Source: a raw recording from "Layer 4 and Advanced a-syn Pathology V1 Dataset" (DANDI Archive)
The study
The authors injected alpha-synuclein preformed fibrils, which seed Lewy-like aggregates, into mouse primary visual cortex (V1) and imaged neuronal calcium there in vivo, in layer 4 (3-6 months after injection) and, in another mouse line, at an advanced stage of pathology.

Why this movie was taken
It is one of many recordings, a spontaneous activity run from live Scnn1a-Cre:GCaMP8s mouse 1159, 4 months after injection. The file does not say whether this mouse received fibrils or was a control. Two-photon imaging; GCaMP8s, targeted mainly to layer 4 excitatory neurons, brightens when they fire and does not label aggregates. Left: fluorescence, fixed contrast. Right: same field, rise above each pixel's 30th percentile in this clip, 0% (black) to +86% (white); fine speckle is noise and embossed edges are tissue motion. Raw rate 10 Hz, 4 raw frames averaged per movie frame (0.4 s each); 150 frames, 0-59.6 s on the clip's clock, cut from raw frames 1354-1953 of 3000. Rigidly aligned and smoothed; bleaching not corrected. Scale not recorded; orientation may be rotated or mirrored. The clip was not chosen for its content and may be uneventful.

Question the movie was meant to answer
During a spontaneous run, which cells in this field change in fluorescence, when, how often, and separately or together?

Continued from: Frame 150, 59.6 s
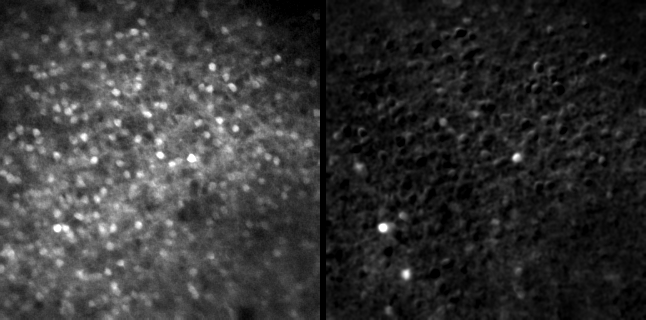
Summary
Layer 4 excitatory neurons in V1 receive thalamic and recurrent input, while inhibition limits their firing; spike-driven calcium entry brightens GCaMP8s. Without a programmed stimulus, this network stayed sparse for the whole minute, with about 4-5 of some 260 labelled somata clearly active at a typical moment. At 0.0 s about a dozen scattered somata were raised. Individual neurons then fired in staggered episodes, some far outlasting the 200 ms half-decay of GCaMP8s in mouse brain (PMC10060165), probably through repeated spiking. Four upper-edge neurons rose together at 16.0 s. Their strongest member surged again at 22.0 s, neighbours joined by 24.8 s, the group rose once more at 26.4-27.2 s, and it faded by about 30 s. Activity then passed through upper-central (32.4 s), lower-left (33.6 s) and bottom-edge neurons (35.2 s), while an upper-right neuron fired in repeated episodes between about 35 and 52 s. Around 40.0-40.4 s some 16 scattered cells were active together. The upper-edge group returned around 47-51 s, and a few separate neurons were active at 59.6 s. Neuropil rose and fell by about 10-20% within a frame or two. Somata usually rose slightly with it rather than dropping below baseline, so the dark holes mostly mark cells that brightened less than their surroundings, not a loss of focus; a focus change is best supported around 14-20 s.

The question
The movie answers partly. It shows clearly that a small, changing minority of neurons brightens, mostly at different times. Several recur: the upper-right neuron (35-52 s), the lower-left plateau neuron (0-12 s and again 24-30 s), and the lower-left and left bottom-edge neurons (about 35-41 and 56-60 s). Others appear only briefly. Two sets fire together repeatedly. The upper-edge neurons do so at 16.0-18.4, 22.0-28 and 47.2-51 s, with staggered onsets after the first; the four core cells' signals, corrected for neuropil, correlate at 0.56-0.87. The lower-left and bottom-edge pair correlates at 0.85. Brief wider recruitment, up to about 6% of somata, occurs at 24.8 and 40.0-40.4 s, but no population-wide volley is seen. Exact event rates and spike counts cannot be read, because of 0.4 s averaging, display saturation, motion and the percentile baseline.

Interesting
Upper-edge neurons repeatedly co-activate more than expected when their traces are shifted in time against one another, and so does the lower-left and bottom-edge pair. They could be local ensembles with shared thalamic input or recurrent connections. Confidence is moderate for recurrence, since the groups were picked after seeing them and one minute holds few episodes, and low for mechanism. All 3000 frames would check recurrence; holographic stimulation of one member with recording of the others would test local excitation.

Some neurons hold calcium signals for several seconds. Repeated spiking is likely, but slow clearance or unusual indicator expression could contribute. Confidence is high that the signals persist and moderate that spiking causes them. Targeted cell-attached recording during imaging would separate these. Layer 2/3 of somatosensory cortex became more active nine months after striatal fibril injection (PMC8643497), so comparing fibril-injected and control mice here would test any link to pathology.

New bursts often coincide with neuropil rises (22.0, 24.4, 40.0, 46.4 s). Neuropil in V1 can fluctuate coherently over the cortical surface without a stimulus (PMC5519560), so shared input is plausible, and the rises are strongest in different regions on different occasions. Movement in depth, out-of-focus light and spill of neuropil signal into somata could contribute. Arousal might drive both, although layer 4 excitatory cells hardly responded to running in darkness (PMC5030095). Confidence is moderate that the rises are not simple defocus and low for their cause. Running and pupil recording, with a calcium-insensitive red marker to correct focus, would test this.

